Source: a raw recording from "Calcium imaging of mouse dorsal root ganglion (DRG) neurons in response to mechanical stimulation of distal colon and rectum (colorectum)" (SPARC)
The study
The authors remove mouse colorectum with its spinal nerves and dorsal root ganglia (DRGs) still attached, keep them in warm Krebs solution, and image the ganglia while stimulating the colorectum mechanically (distension, mucosal shear) and then chemically, to characterise colorectal afferents and locate them among the DRGs.

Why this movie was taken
It is one of many recordings across ganglia, mice and stimuli, not picked for what it shows. It films the L2 DRG of a female, 17.5 weeks, zymosan group. VGLUT2 sensory neurons express GCaMP6f (brighter when calcium rises); only a small share of a ganglion's neurons serve the colon. From the file name, the stimulus is probably graded distension (steps from 15 to 60 mmHg); onset times are not recorded. Widefield, 175 frames over 0 to 34.8 s, one in 12 of 2100 kept, so brief events can be missed. Scale not recorded. Top: fluorescence as deposited, reduced in size. Bottom: the same field aligned, each spot's rise over its baseline relative to its surroundings (black none, white 4%), lightly smoothed in space and time; it hides field-wide changes, and movement, focus shifts or debris can light it up. Rings or crescents there when tissue shifts are probably dust.

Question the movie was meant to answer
Do any neurons in this ganglion change their calcium signal during the recording, and if so, where and when?

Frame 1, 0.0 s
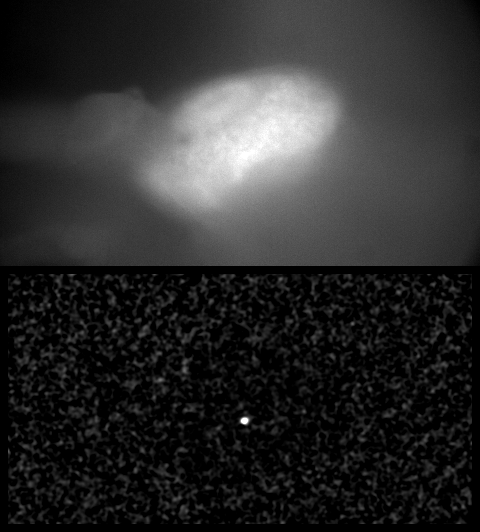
The L2 dorsal root ganglion holds the cell bodies of sensory neurons whose axons run out to the periphery, some of them to the colorectum, and in toward the spinal cord. In colonic afferents, stretch of the gut wall opens mechanically gated channels in the endings. If the depolarisation reaches threshold, spikes travel up the axon and can invade the soma, where voltage-gated channels admit calcium. GCaMP6f in VGLUT2 neurons reports that calcium, rising quickly and decaying over a substantial part of a second or longer after a burst. Graded distension, the probable stimulus, would test which cells respond and at what pressure; zymosan is used in other work to sensitise such afferents.

The ganglion glows as a dense oval beside a dimmer nerve or root, because resting indicator in many packed, overlapping somata adds up in widefield. Most of its neurons show no local rise above baseline. One compact, round, soma-sized spot near the middle of the ganglion's lower margin is already strongly raised, so one neuron probably has high calcium as recording begins. With stimulus onset unknown, it could be firing spontaneously or already responding to distension; a single frame cannot exclude debris. Whether it decays like a calcium transient will help decide.

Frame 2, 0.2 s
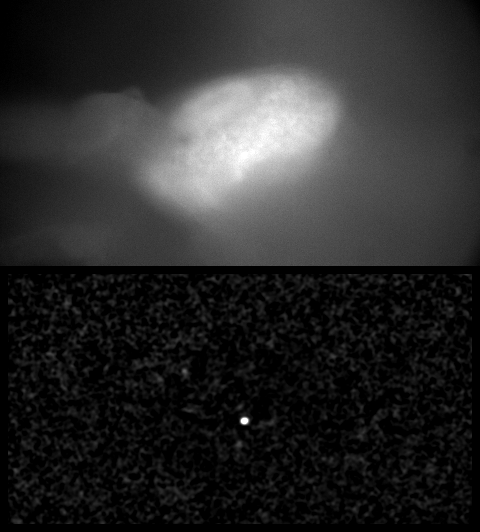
The same neuron near the ganglion's lower margin still holds its calcium high 0.2 s later, and no other soma has clearly joined it. Its spot keeps the same place, size and round outline, which argues against drifting debris, though a stuck particle or slight focus change remains possible. The persistence does not yet separate continued firing from the tail of an earlier burst. GCaMP6f would have lost only part of its signal in this time, and the spot is at the top of the display range, so a modest fall would not show.

A much fainter spot at the ganglion's edge, on the side where the nerve or root joins, is present in both frames. It could be a weakly active or deeper soma, but it barely exceeds the background flicker. The rest of the ganglion shows no local rise, so there is no sign so far of a group of afferents being recruited together.

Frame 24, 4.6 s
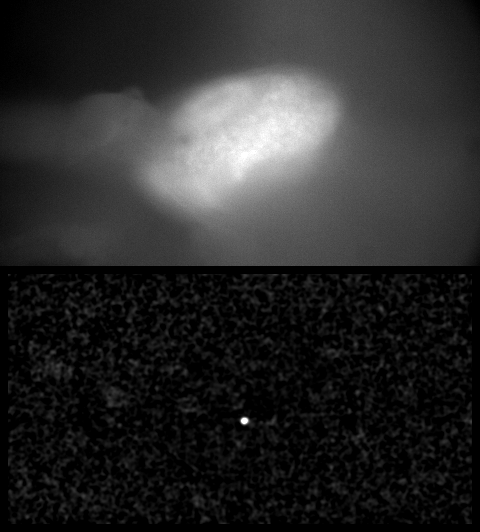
The same single neuron is still firing rather than coasting on an earlier burst. Its calcium sags at about 2.0 s, climbs to its highest level by 2.8 s, stays there to about 4.2 s and only eases slightly by 4.6 s. A renewed rise needs fresh calcium entry, and in DRG somata GCaMP6f usually returns to baseline within 1 to 2 s (PMC6513768), so slow clearance of one burst cannot explain the whole plateau. A stuck particle should not dim and recover in place either. The spot is at the top of the display range for most of this time, so smaller swings could be hidden. The ganglion holds still throughout, although a pressure step in the gut might be expected to tug it through the attached nerve. That favours spontaneous firing over a response to a distension that has just begun, without excluding a gut already held under pressure.

The faint spot at the ganglion's nerve-side edge is strongest near 2 s and lost in the background by 4.6 s. Signal also appears at this place in a mucosal-shear recording of the same ganglion, so a weakly active soma is possible. Weak, diffuse patches over the nerve side are no clearer.

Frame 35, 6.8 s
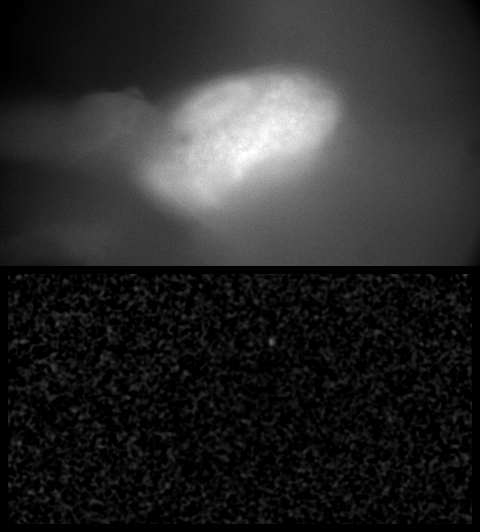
The neuron near the ganglion's lower margin goes quiet just before the gut is probably first distended. Its calcium eases from about 4.6 s, drops steeply between 5.6 and 6.2 s, is lost in the background by 6.4 s and is only beginning to return at 6.8 s. A fall over about a second fits firing that slows or stops, after which calcium is pumped out or buffered and GCaMP6f releases its bound calcium. Display saturation blurs when the decline began.

Between 6.4 and 6.8 s the whole ganglion then shifts slightly, as if pulled through its nerve. This probably marks the first pressure step; a published version of this preparation uses 5 s steps of 15, 30, 45 and 60 mmHg (PMC6513768). The neuron's long discharge came before it and so was probably spontaneous.

A weak, compact spot appears at the ganglion's opposite, upper margin at 6.2 to 6.4 s and persists at 6.8 s. It may be a second neuron beginning to respond as the step starts: another recording of this ganglion shows strong, prolonged activity at the same place. Its coincidence with the shift leaves movement possible. An irregular patch on the nerve side brightens only briefly, more like tissue movement than a soma.

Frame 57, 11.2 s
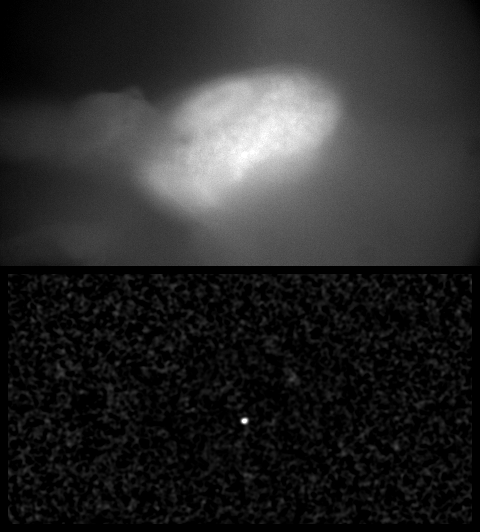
The same lower-margin neuron is active again, now in bouts. Its calcium is back up by 7.6 s, highest at 8.0 to 8.2 s, falls to a remnant by 9.8 s, then climbs again by 10.4 s and stays raised at 11.2 s. Each rise and fall happens in place while the ganglion itself moves, so a stuck particle is now unlikely. Each rise probably reflects new spikes admitting calcium faster than it is cleared, and each fall a pause or slowing of firing.

The ganglion stays displaced from about 7.0 to 11.0 s and then begins to slide back, which fits one held pressure step of nearly 5 s. The bouts fall inside this step, but the neuron was at least as active before it, and waxing and waning is hard to explain by a steady hold. Spontaneous bursting is the simpler reading. Gut contractions are less likely if the Krebs contained nifedipine, as in a published version of this preparation (PMC6513768).

The compact spot at the upper margin persists to about 7.4 s and is gone by 7.8 s, so it lasted a little over a second around the start of the step. That suits a brief discharge in a second neuron, still unconfirmed. A diffuse nerve-side patch at 8.2 s, bordered by a dark area, suggests the nerve moved by itself. No other soma clearly joins.

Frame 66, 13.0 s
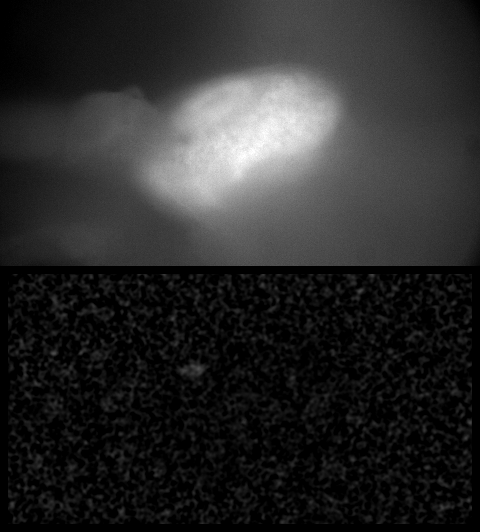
The lower-margin neuron ends its latest bout and returns to baseline. Its calcium drops at 11.2 to 11.4 s, holds a lower level to 11.8 s, pauses again near 12.4 s and is lost in the background by 12.8 s. The stepwise fall takes longer than the one near 6 s, so firing probably became sparse, with a few late spikes, rather than stopping at once; pumps, buffers and GCaMP6f unbinding then finish the decline. It starts as the ganglion slides back at 11.0 to 11.4 s, probably the release of the first pressure step, so a loss of drive is possible, although earlier pauses needed no such cue.

Near the ganglion's upper, nerve-side edge a faint, diffuse patch begins at about 12.4 s and strengthens to 13.0 s. It is several times wider than the lower neuron and could be a deeper, out-of-focus neuron or a pair of them. The ganglion begins its next displacement only at about 12.8 to 13.0 s, probably the second pressure step, so movement does not explain the start of the patch, although it may add to it. No compact soma is recruited.

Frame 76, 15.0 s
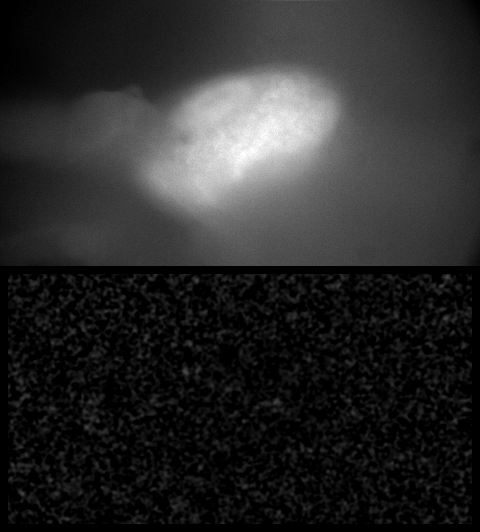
The lower-margin neuron probably fires a brief discharge as the second pressure step begins, and a close neighbour seems to join it. The neuron's spot is weak at 13.0 s, clear from 13.2 to 13.6 s, down to a faint point by 14.0 s and gone by 15.2 s. It has the same place and width as in the long bouts, so this is the same cell with a smaller calcium load, perhaps a few spikes or only one. A second, dimmer focus touches it from about 13.2 to 14.2 s, which makes the signal look elongated. It may be an adjacent soma: a focus at the same offset also lights up, at times without the neuron, in a mucosal-shear recording of this ganglion. The ganglion is displaced from about 13.0 to 14.0 s, so some contribution from movement remains possible.

The diffuse patch near the upper, nerve-side edge persists to about 13.8 s and resolves into two parts. The part nearer the nerve becomes a compact spot and is still visible at 15.0 s. Because the ganglion has settled by about 14.4 s, this lingering spot is more likely weak calcium in one or two cells than movement. The ganglion is otherwise quiet.

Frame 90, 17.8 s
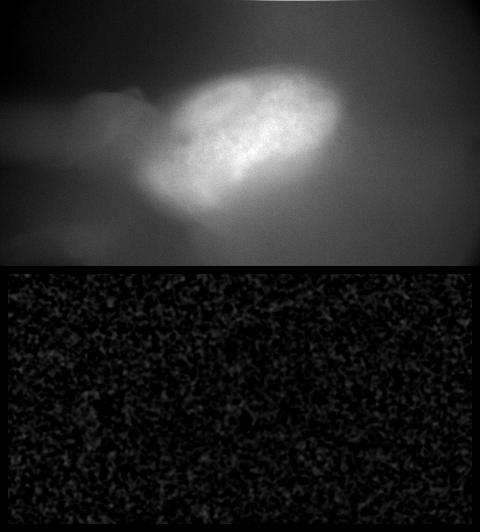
The bursting neuron fires one more brief discharge, then falls silent. Its spot is absent at 15.4 s, clear at 15.8 to 16.2 s and almost gone by 16.4 s. It has the same width as in the long bouts and lies at nearly the same place, so it is probably the same cell with a smaller calcium load. One spike or a few would be enough: in DRG somata single spikes give visible GCaMP6f transients that fade within 1 to 2 s (PMC6513768). With the similar pulse near 13.4 s, it suggests firing is dwindling from sustained bouts to isolated discharges.

The ganglion holds its displaced position throughout this pulse, so neither a tissue shift nor falling pressure is needed to explain it. Adaptation of the ending or a waning spontaneous episode remain possible. The ganglion then slides back between 17.6 and 17.8 s, probably the release of the second pressure step after nearly 5 s, and no neuron rises with that release.

The compact spot near the upper, nerve-side edge stays weakly visible to 16.2 s and fades by about 16.6 s without any change in tissue position. That favours weak calcium over movement, though it never becomes strong enough to confirm a neuron.

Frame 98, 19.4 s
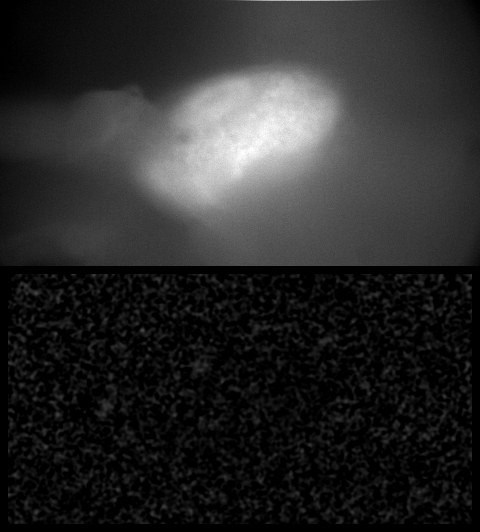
The bursting neuron stays silent: from 17.8 to 19.4 s its site at the lower margin shows no calcium rise above the flicker, so any firing is too sparse to lift GCaMP6f. This extends the pause after the brief pulse near 16.0 s and fits firing that has died down, although the earlier bouts leave a restart possible.

A faint, diffuse patch appears at the ganglion's upper, nerve-side edge at about 18.4 s and holds its place to 19.2 s. It lies in the same region as the patch seen from 12.4 s. The ganglion is at rest and steady from 17.8 to 19.2 s, probably the pause between pressure steps, so a tissue shift does not explain it. Weak activity in a deeper, out-of-focus neuron is the likelier reading, though it barely exceeds background and has no clear soma outline. Fainter patches over the adjoining nerve or root change shape and come and go, more like movement of the nerve than calcium in a cell body.

At 19.4 s the ganglion shifts abruptly and further than before, which probably marks the third and stronger pressure step. No neuron answers it at once.

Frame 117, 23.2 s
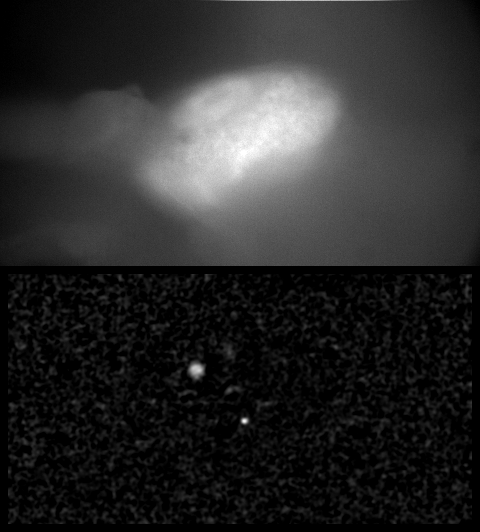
A second neuron has probably joined the ganglion's activity, and the first has restarted. At the lower margin, the bursting cell's site is quiet through 21.2 s, clearly raised from 21.4 to 21.6 s and brighter still by 23.0 s. The cell has resumed firing after nearly five quiet seconds, and a signal lasting this long without fading needs repeated spikes.

Near the upper, nerve-side edge, calcium builds slowly from about 22.2 s, then rises strongly between 22.8 and 23.2 s into a round, soma-like spot, as expected if a burst of spikes opens voltage-gated calcium channels. It lies where the diffuse patch was seen at 18.4 to 19.2 s, so weak firing of this cell could explain that patch.

The ganglion has been held displaced and nearly steady since 19.4 s, probably by the third pressure step, and the dust crescents seen since then mark the same shift. The two cells therefore begin about two and three seconds into a held step, rather than as pressure rises. Slow recruitment by a sustained stretch is possible, and so is coincidence. The steady hold makes movement a poor explanation for either signal. A fainter, small patch beside the upper cell rises from about 21.8 s and may be a third soma.

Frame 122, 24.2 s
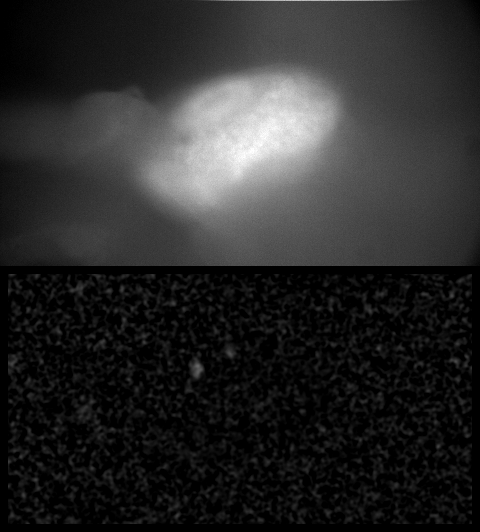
Both active cells are now losing calcium, at different rates. The lower neuron weakens by 23.4 s and is almost gone by 23.6 s, so the discharge that began around 21.4 s has ended. That fall is quicker than the roughly one-second fades of the long bouts, and probably reflects a smaller calcium load. The spot keeps the place and width it had in those bouts, which supports the same cell.

The upper, nerve-side neuron peaks at about 23.4 s, then dims in place and is still above background at 24.2 s. This gradual fall resembles calcium clearance and indicator unbinding after one burst, perhaps with a few late spikes. Both declines start while the ganglion and the dust crescents are still steady, which favours calcium over tissue movement.

At 24.2 s the crescents vanish as the ganglion slides back, probably the release of the third pressure step. Both cells had therefore quietened before the release, so loss of stretch did not end their bursts; adaptation or spontaneous pausing could. The upper neuron's narrower outline at 24.2 s may include a small effect of that shift.

The faint patch beside it persists across the shift and could be a third, weakly active soma, but is unconfirmed.

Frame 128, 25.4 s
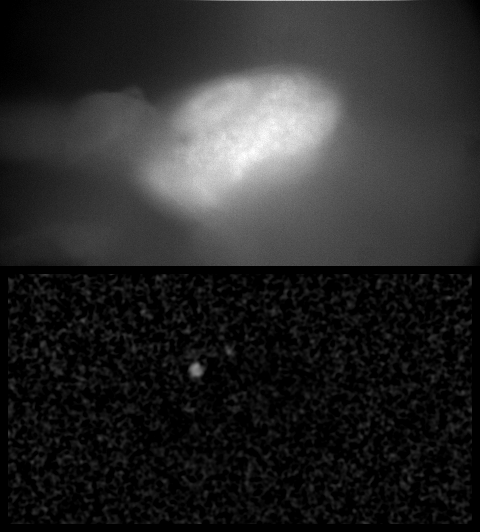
The upper, nerve-side neuron probably fires a second burst, and it does so while the gut is probably relaxed. Its calcium falls almost to background by 24.6 s, then climbs from 24.8 s to a bright, round, soma-like spot at 25.4 s. The steady build-up suggests several spikes admitting calcium faster than it is cleared, although smoothing in time also slows the apparent rise. The ganglion slid back mostly by 24.4 s and is close to rest and nearly still from 24.8 s, so the climb is unlikely to be movement, though the last of that shift may have deepened the dip. If the displacement marks gut pressure, this burst starts in the pause between steps. That argues against direct drive by stretch and favours spontaneous firing or an after-effect of the step.

The small neighbouring spot stays raised throughout and is strongest at 24.6 to 24.8 s, when the upper neuron is at its weakest. It also keeps its signal as the ganglion moves from one position to the other. A third, weakly active soma is therefore fairly likely; signal at the same place in a mucosal-shear recording of this ganglion supports it. The lower-margin neuron stays quiet, so the two main cells are not firing in step here.

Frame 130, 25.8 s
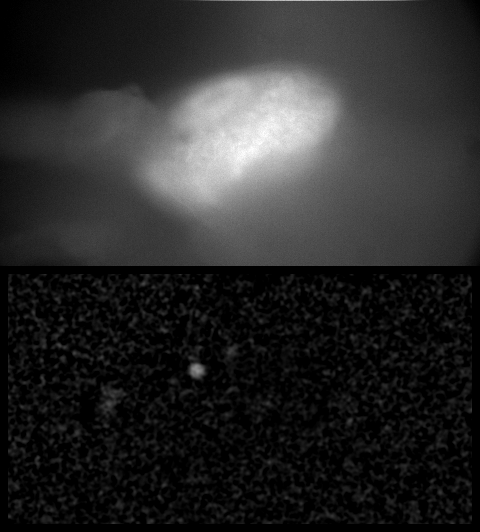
The upper, nerve-side neuron reaches the crest of its second burst. The soma-like spot stays in place, is brightest at about 25.6 s and only slightly dimmer at 25.8 s, without the steep fall expected if firing had stopped well before. Spikes are probably still admitting calcium about as fast as it is cleared, or have just begun to slow; 0.4 s, with smoothing in time, is too short to tell these apart.

The ganglion shifts abruptly between 25.6 and 25.8 s, further than at any earlier step, and a diffuse patch over the nerve or root appears with a dark area beside it. This probably marks the fourth and strongest pressure step. The neuron's calcium was already high before it, so the step did not start this burst, and the signal barely changes as the tissue moves, which again favours calcium. The faint arcs that appear near the active soma are probably dust left behind by the shift.

The small neighbouring spot blurs at the same moment but loses little of its total signal, so a weakly active third soma remains plausible. The lower-margin neuron stays quiet and does not respond at once to the step.

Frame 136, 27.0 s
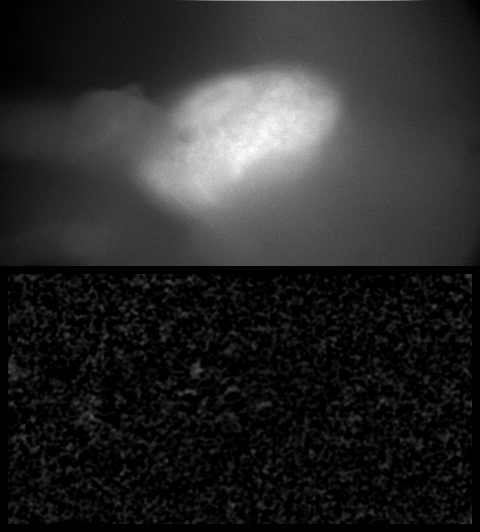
The upper, nerve-side neuron ends its second burst. Its calcium slips by 26.0 s, falls steadily and is barely above background at 26.8 s. A loss spread over about a second fits firing that has stopped or become sparse, with pumps and buffers clearing calcium and GCaMP6f unbinding it, much like this cell's fall after its first burst. The crest at 25.6 s was therefore close to the end of the discharge, rather than the start of prolonged firing.

Apart from a brief rebound at 26.0 s, the ganglion stays displaced by the probable fourth pressure step, and the dust arcs below the cell stay with it. The burst thus dies away while the gut is probably held at its highest pressure, which is hard to reconcile with a cell driven by sustained stretch. A slight regain at 27.0 s comes while the ganglion is almost steady and may be the first sign of renewed sparse firing. A diffuse nerve-side patch changes place, so the nerve itself may still be moving.

The small neighbouring spot is compact at 26.0 to 26.2 s, then fades slowly alongside the neuron, as a weakly active soma would, but it remains unconfirmed. The lower-margin neuron stays quiet.

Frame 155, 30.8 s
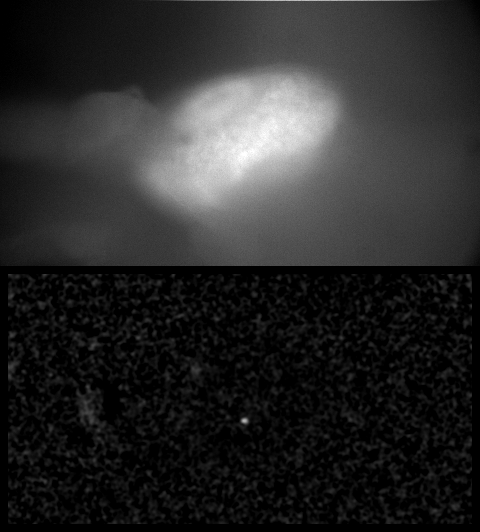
The lower-margin neuron resumes brief discharges after about three and a half quiet seconds. Its spot is absent at 27.0 s, brightest at 27.4 to 27.6 s, a faint remnant at 28.2 s and gone by 28.8 s, as expected if a short burst of spikes admits a pulse of calcium that is soon cleared. The ganglion and dust arcs stay steady throughout, which argues against a tissue shift. A second, weaker pulse begins at about 30.2 to 30.4 s and peaks at 30.6 s. The ganglion slides back only after that, by 30.8 s, when the arcs vanish and a nerve-side patch with a dark border appears, so this pulse is not caused by the shift or by release of the probable fourth pressure step. Separate pulses about three seconds apart within one held step suggest intermittent, probably spontaneous firing rather than steady drive by stretch.

The upper, nerve-side neuron stays weakly raised, with modest peaks at about 27.4 s and 29.6 s, then fades. Sparse firing could produce these humps, because they rise and fall while the tissue is held still; a constant displacement could add to the level between them. No other neuron clearly joins.

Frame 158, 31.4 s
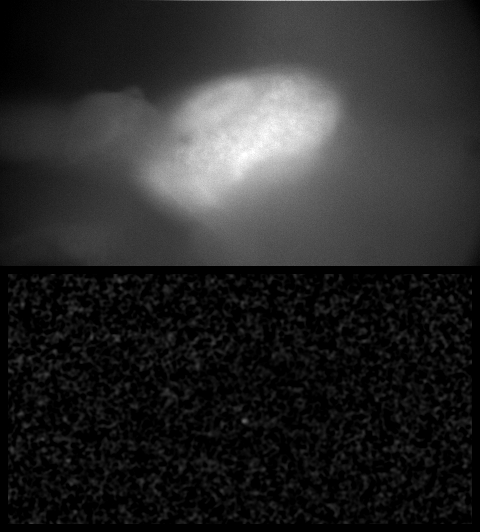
The lower-margin neuron is clearing the calcium from its latest discharge. Its spot is already past its peak at 30.8 s, dims in place through 31.0 and 31.2 s, and is a weak remnant at 31.4 s. With no new rise, firing has probably stopped or become sparse, leaving pumps and buffers to lower calcium while GCaMP6f unbinds it. The partial loss over 0.6 s is somewhat slower than the decay after the pulse at 27.4 s, so a late spike or two may have been added, but both are probably short bursts with small calcium loads.

The ganglion has mostly slid back by 31.0 s, probably as the fourth pressure step is released, and the nerve-side patch and its dark border are gone by 31.4 s. The neuron's remnant outlasts most of that movement and keeps its place, which favours calcium as its source.

The upper, nerve-side neuron's faint remaining signal merges with the background by about 31.2 s, with no sign of a new burst at the release. No other soma is recruited.

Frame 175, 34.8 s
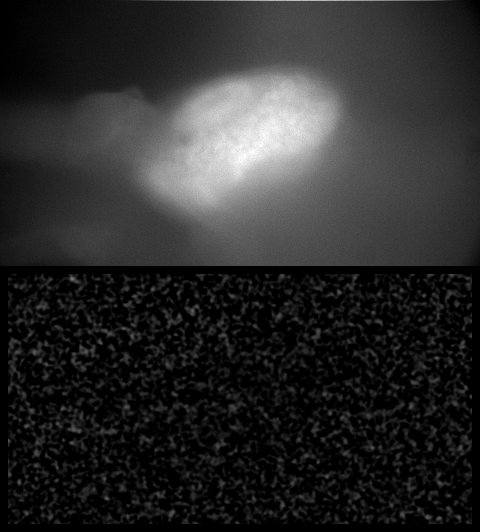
The lower-margin neuron finishes clearing its last calcium pulse and stays quiet to the end. Its remnant at 31.4 s is lost in the background by about 32.2 s and does not return, although pulses about three seconds apart earlier mean this silence need not be permanent.

The upper, nerve-side neuron probably fires weakly once more. A faint patch builds there from 31.8 s, takes the place and about the size of the earlier soma-like spot at 32.2 to 32.6 s, and is gone by 33.2 s. The ganglion is still, with the probable last pressure step already over, so this looks like sparse firing without stretch. A weak patch at the nerve junction at 34.2 s looks more like movement. Flicker rises everywhere at 34.8 s, probably because time smoothing runs out of frames, so weak activity could be hidden.

Overall, one neuron very probably fired repeatedly and a second probably burst twice, out of step, without group recruitment. Four held displacements of the ganglion probably mark the pressure steps, and neither cell followed them: the first was most active before them, and the second's strongest bursts began late in one step and in the pause after it. Spontaneous firing is the simplest reading; distension sensitivity remains unproven.

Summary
Sensory neurons in this L2 ganglion carry signals from the periphery to the spinal cord. Spikes that invade a soma open voltage-gated calcium channels, and GCaMP6f brightens until pumps and buffers clear the calcium. One small neuron near the lower margin was already high at 0 s and stayed high, with a dip at 2 s, to about 5 s, fell to baseline by 6.4 s, then had bouts from about 7.4 to 9.8 s and 10.2 to 12.6 s. Shorter, weaker pulses followed at the same place around 13.4, 16, 21.4 to 23.4, 27.5 and 30.6 s. A second neuron, near the upper, nerve-side edge, rose by 23.2 s, dipped at 24.6 s, rose again to a crest at 25.6 s and faded by 26.8 s, with weaker rises near 27.4, 29.6 and 32.4 s and faint earlier ones near 13 and 19 s. Firing is the likely cause, inferred from calcium. The whole ganglion was displaced four times, at about 6.5 to 11, 13 to 17.6, 19.4 to 24 and 25.7 to 30.7 s. These holds match the 5 s pressure steps of a published version of this preparation (PMC6513768), so they probably mark the distension.

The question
Yes: one neuron very probably changes its calcium repeatedly, and a second probably does so twice strongly. The first, at the lower margin, is high at 0.0 and 11.2 s but absent at 6.4, 12.8 and 19.4 s. It moves with the tissue, keeps one place and width, and is active at the same place in two other recordings of this ganglion, so debris is unlikely. The second, at the upper, nerve-side edge, is absent or doubtful at 19.4 s, clear at 23.2 and 25.8 s, and absent at 34.8 s. Its two main rises happen while the ganglion is nearly still, so movement does not explain them. Weaker candidates are a spot beside the second neuron from about 22 to 27 s, one at the upper margin from 6.2 to 7.4 s as the first step began, and a close neighbour of the first neuron at 13.2 to 14.2 s. Weak, deep or very brief responses could be missed. Neither main cell follows the probable pressure steps, so the movie does not show that distension drives them.

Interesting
1. The lower-margin neuron is probably spontaneously active. It fired for about 5 s before the first displacement, did not fire more at later, stronger steps, and also pulses before and during mucosal shear in another recording. It moved from sustained calcium to short pulses, perhaps as a spontaneous episode waned. Zymosan sensitisation could contribute, but one cell cannot show it. Long unstimulated baselines in zymosan and saline mice would test this.

2. The two neurons were mostly out of step with each other and with the probable steps. The second began about 3 s into the third step, burst again in the pause after it, and faded during the fourth. A slow after-effect of repeated distension or independent spontaneous firing could explain this. With so few events, confidence is low. Synchronised pressure records, repeated steps and retrograde tracing from the colon would decide.

3. The upper neuron's signal is more than twice as wide as the lower one's, and dimmer. It may be a larger soma, perhaps of another afferent class, or simply lie deeper and out of focus. The width difference is clear, its cause is not. Confocal imaging, soma measurement and conduction velocity would decide.

